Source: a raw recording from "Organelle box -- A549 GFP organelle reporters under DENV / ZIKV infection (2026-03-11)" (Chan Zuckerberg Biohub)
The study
Live A549 human lung adenocarcinoma cells, each well carrying one GFP-tagged organelle marker, were filmed by spinning-disk confocal in uninfected, Dengue-virus-infected and Zika-virus-infected wells. With this marker there are 18 uninfected fields (wells A1, B1), 9 Dengue fields (C1) and 9 Zika fields (D1).

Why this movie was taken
It is one uninfected control field, well A1, from that collection; nobody chose it for what it shows, and it may be uneventful. Left panel: GFP-tagged MAP1LC3B, a marker for autophagosomes, as a maximum projection that may not span the whole cell depth, shown with gamma 0.7; the brightest parts can saturate. Right panel: label-free phase of the same field, one plane. There are only 4 frames, at 0, 6, 12 and 18 h after the first; filming began a few hours after virus was added to the infected wells. Scale 0.353 µm per pixel. Cells can move, divide or detach unseen between frames. No correction for bleaching, drift or focus was added. The predicted nucleus and membrane channels are not shown.

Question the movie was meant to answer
In uninfected cells, how do the distribution and brightness of the MAP1LC3B signal, and the cells' number and shape, compare from frame to frame over 18 h, as a reference for the infected wells?

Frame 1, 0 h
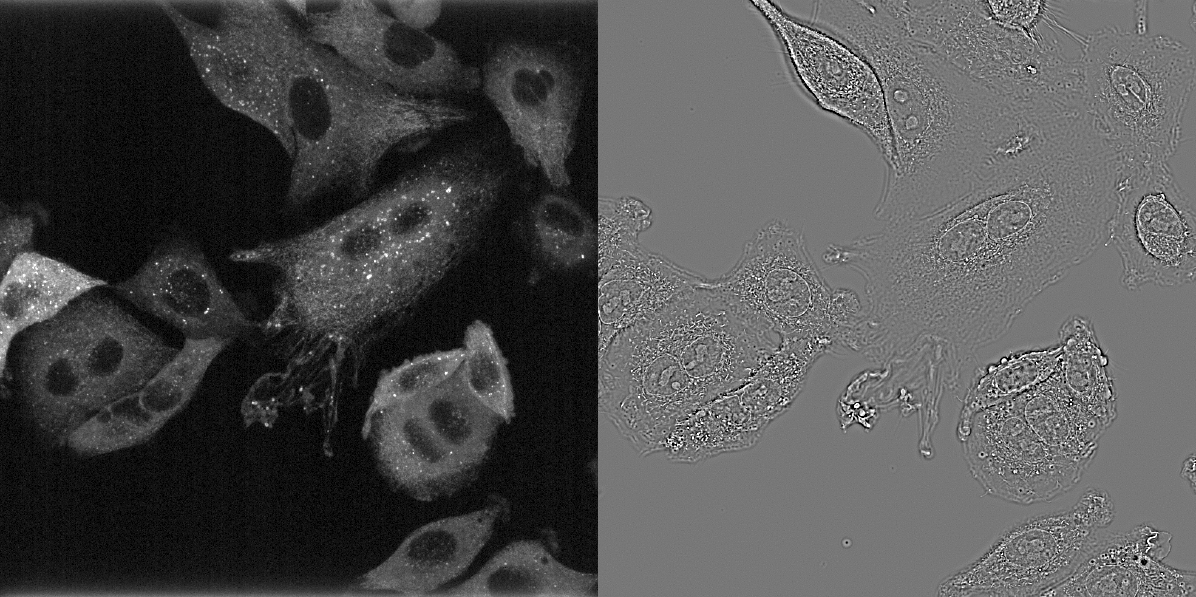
These A549 lung carcinoma cells carry GFP-MAP1LC3B (LC3), which reports autophagy by changing location. Soluble LC3-I is spread through the cytoplasm. When a cell builds an autophagosome, it conjugates LC3 to phosphatidylethanolamine, and the membrane-bound LC3-II appears as a punctum. The vesicle then fuses with lysosomes, where acid quenches GFP and LC3 on the inner membrane is degraded. Puncta number therefore reflects the balance of formation and clearance, not flux alone. In other work, Dengue and Zika viruses use LC3 and other autophagy components (PMC6334974); this uninfected field shows how much LC3 and the cells vary without virus.

At the start, the cells appear to be at basal autophagy: most LC3 is diffuse and weaker over the nuclei, with scattered puncta. The cells differ widely. The large spread cell at the centre, with two nuclei, has many bright puncta around them, a dim neighbour has a few near its nucleus, and another binucleate cell is almost smooth. Overall brightness probably reflects reporter expression as well as autophagy, so it is a poor measure by itself.

Phase shows sparse, mostly well-spread cells with free substrate to move into. The central cell trails thin strands and a punctate membrane patch, probably retraction fibres left by migration, although debris from another cell is possible. At the top edge, a partly visible cell has rounded up on taut retraction fibres, and its LC3 is even with no nuclear shadow, as expected in mitosis once the nuclear envelope has broken down; chromosomes are not labelled, so this is probable only.

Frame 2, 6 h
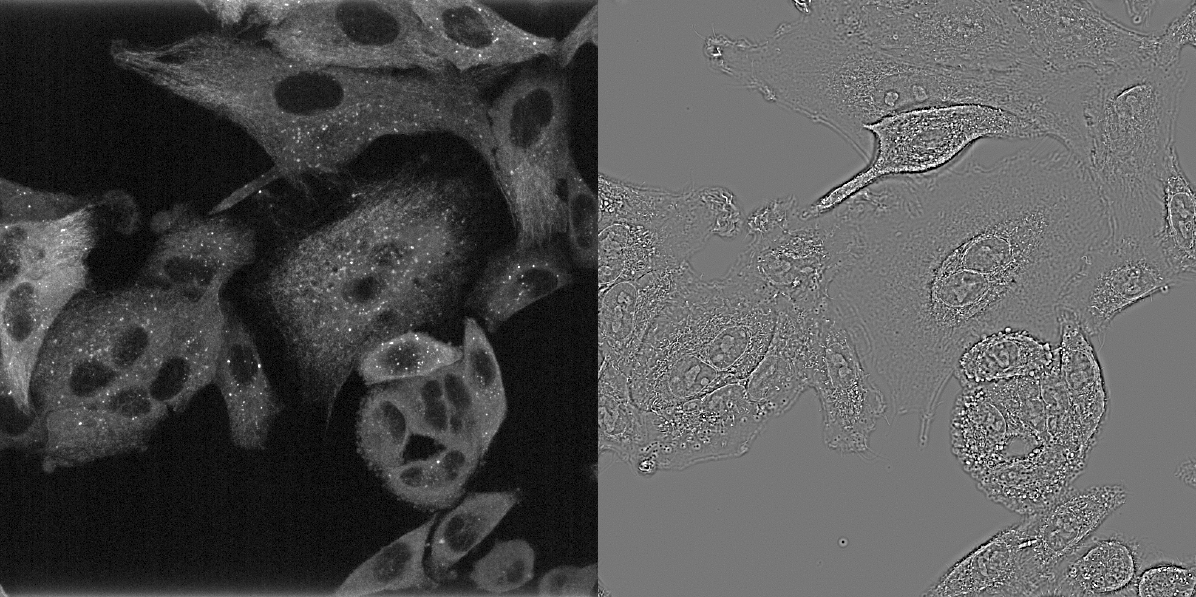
Autophagosome load shifts in opposite directions in neighbouring cells, with no field-wide induction, as expected of basal autophagy tuned cell by cell. The large central binucleate cell has about a third fewer of its brightest puncta, and its diffuse LC3 now outlines small LC3-free compartments, probably vacuoles or other organelles. The previously smooth binucleate cell to its left now carries scattered puncta, and the cell capping the compact cluster, which had only a few, now has many around its nucleus. These changes may reflect altered formation, clearance or both. LC3 also looks streaked toward the edges of several spread cells, perhaps because cytoplasm is channelled between cytoskeletal bundles.

The cells remain motile. The central cell has spread more broadly and lost nearly all of its trailing strands, leaving one thin tail, which suits retraction fibres being withdrawn or broken. The dense spindle cell has turned and moved along its spread neighbour, and the puncta moved with it, so many are probably its own.

The population is probably dividing, though no division was filmed. The compact cluster shows more nuclei, now around an LC3-free gap, and the single cell below it has given way to two lying side by side. No cell death is evident.

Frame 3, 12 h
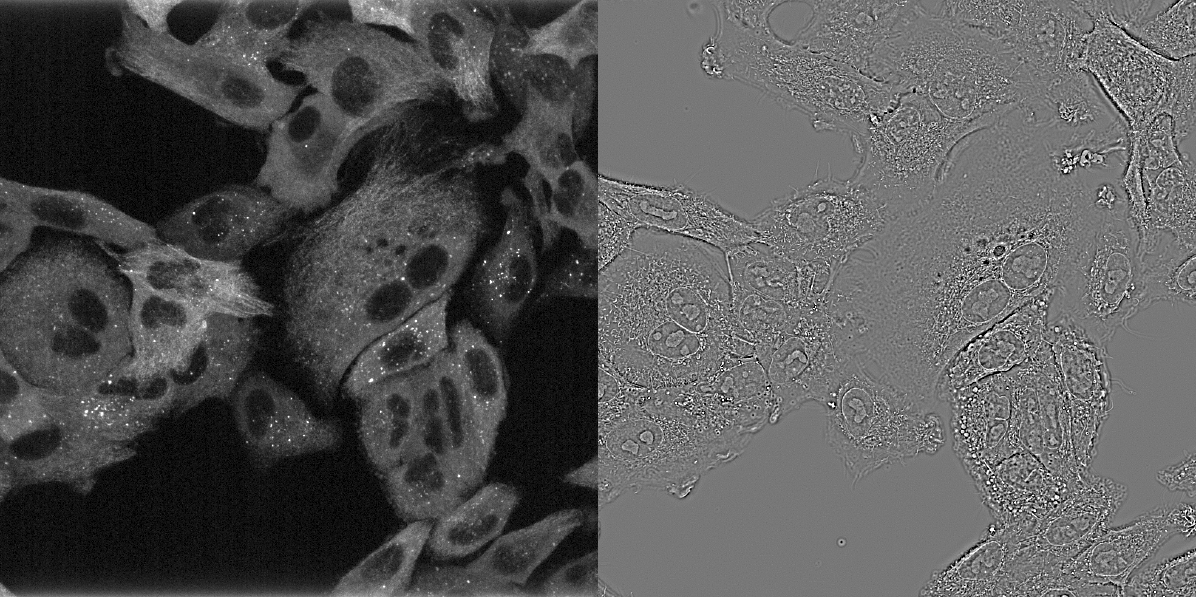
Autophagosome load is still being set cell by cell, with no field-wide trend. The central binucleate cell continues to lose bright puncta, with fewer than a third of its brightest ones left since the start, so clearance has probably outpaced formation there. A few larger LC3-free bodies, roughly 3 to 4 µm across, now sit beside its nuclei, where phase shows sharply outlined round bodies that were not there at 6 h; whether they grew from the small, more peripheral compartments is not shown. They could be swollen endolysosomes or lipid droplets; LC3 exclusion alone cannot tell them apart. The binucleate cell to its left, if tracked correctly, has about half as many puncta, while a cell below it carries a tight group of bright puncta near its nucleus. The small neighbour nearby has about the same number as before, now gathered beside its nucleus, and the cell capping the cluster keeps its load.

Migration reshapes the population. The LC3-bright binucleate cell from the left edge has apparently pushed between or over its neighbours, ending in a streaked, fan-like front; nearby nuclei look squeezed. That moves brightness without any change in autophagy. The compact cluster has closed its central gap. The dense spindle cell is no longer recognisable; two cells with hardly any puncta lie where it was, and if they come from it, by flattening or division, its load has gone. Among the upper-right cells, folded clumps in phase lie on the tapered, LC3-containing ends of living neighbours, so they are probably ruffled or retracting cell ends, not remains of dead cells.

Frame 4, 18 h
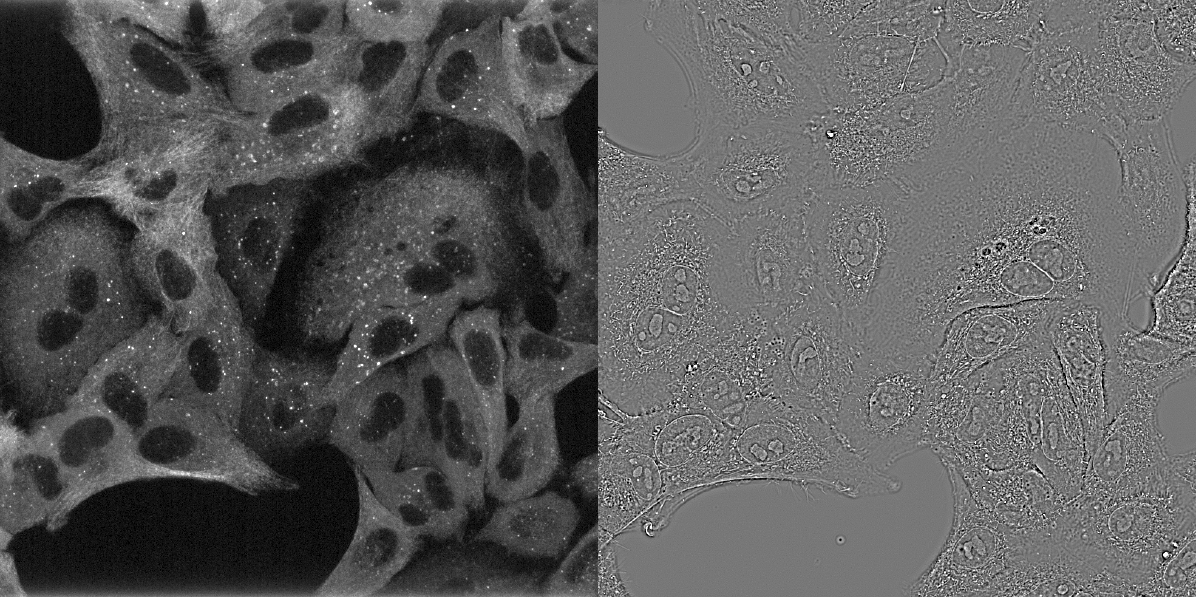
The cells are closing into a near-continuous sheet, while autophagosome load still fluctuates cell by cell. Cells now cover about four fifths of the field, and neighbours have spread and joined, leaving smooth, inward-curving margins around the remaining gaps, as expected if the edge cells are under contractile tension. More nuclei are in view, from division, immigration or both. The ruffled ends among the upper-right cells are gone, and no death is evident.

The central cell's loss of puncta has stopped: its brightest ones are as few as at 12 h, and fainter ones are slightly more numerous, so formation and clearance are probably near balance again. The tight group of puncta below the left binucleate cell is no longer present, and that cell, smoother at 12 h, again has puncta beside its nuclei, so these loads seem reversible within hours. The dim cell beside the central cell keeps its puncta, as does the cell capping the cluster, where some are now large and bright. Near the top, one cell carries larger, partly ring-like LC3 structures, possibly large autophagosomes or LC3 on endolysosomal membranes.

The bright cell's fan-like front is gone; its streaked cytoplasm now stretches between neighbours, and the squeezed nuclei nearby are rounder. The central cell keeps its round, LC3-free bodies, so they last for hours. Its dim rim is probably thin lamella, not LC3 loss.

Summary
Basal autophagy continually makes and clears autophagosomes. GFP-LC3 is diffuse in the cytoplasm as LC3-I and forms puncta when lipidated onto membranes, so puncta report a balance between formation and clearance.

At 0 h, sparse, spread A549 cells showed mostly diffuse LC3, with many puncta in the central binucleate cell and few in some neighbours. By 6 h, the central cell had fewer bright puncta and small LC3-free compartments, while the binucleate cell to its left and the cell capping the compact cluster had gained puncta. By 12 h, the central cell was mostly diffuse, with larger LC3-free bodies beside its nuclei. The left cell was smoother again, though puncta stood out in a few others. By 18 h, the central cell's decline had stopped, the left cell, if tracked correctly, had puncta again, and one cell near the top carried large, partly ring-like structures.

Meanwhile, cells migrated, the central cell lost its trailing strands by 6 h, and a sparse group became a near-continuous sheet. Division probably contributed: one cell at the top edge was rounded and probably mitotic at 0 h, and one cell below the cluster had become two by 6 h. No separation was filmed, and no death was clearly seen.

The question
Largely answered for this field. All four frames show mainly diffuse, nuclear-dim LC3 with scattered puncta and no field-wide induction: bright puncta stay at about 20, 18, 17 and 17 per 1000 µm² of cell area. Three other uninfected fields range from about 16 to 25 without a shared trend. Load changes cell by cell: the central cell's brightest puncta go from about 51 to 33, 14 and 15, and the left binucleate cell rises, falls and rises. Brightness varies mainly between cells, probably with reporter expression; the typical level within cells rises by under a fifth as the layer fills, so no net fading is seen, but overlap, expression and bleaching cannot be separated. Cell-covered area grows from about 43% to 79%, and visible nuclei from roughly 18 to more than 30, through division, immigration or both. Cells go from isolated and spread to joined, with concave free edges. A few fields cannot define the normal range, and six-hour gaps hide events and make identities uncertain.

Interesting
1. LC3-free bodies appear beside the central cell's nuclei by 12 h and persist at 18 h. They arise as its bright puncta dwindle, and the loss stops once they are present. They could be swollen endolysosomes or lipid droplets. Their presence is fairly certain, their identity and any link to autophagy are not. LysoTracker or LAMP1 against a lipid-droplet dye would separate them; bafilomycin would test whether clearance explains the puncta loss.

2. LC3 is streaked in spread cells, most clearly in the bright fan at 12 h. Besides cytoplasm channelled between bundles, LC3 may be binding microtubules, as known from other work (PMC2843706). Confidence is moderate for the pattern, low for the cause. Tubulin co-imaging, nocodazole and a non-lipidatable LC3 mutant would test this.

3. The central cell keeps two nuclei throughout without visible division and stays unusually large. It may be a non-cycling product of failed cytokinesis, or of fusion. Persistence is fairly certain, origin unknown. Faster imaging with membrane, nuclear and cell-cycle reporters would show its history and whether puncta load depends on ploidy.

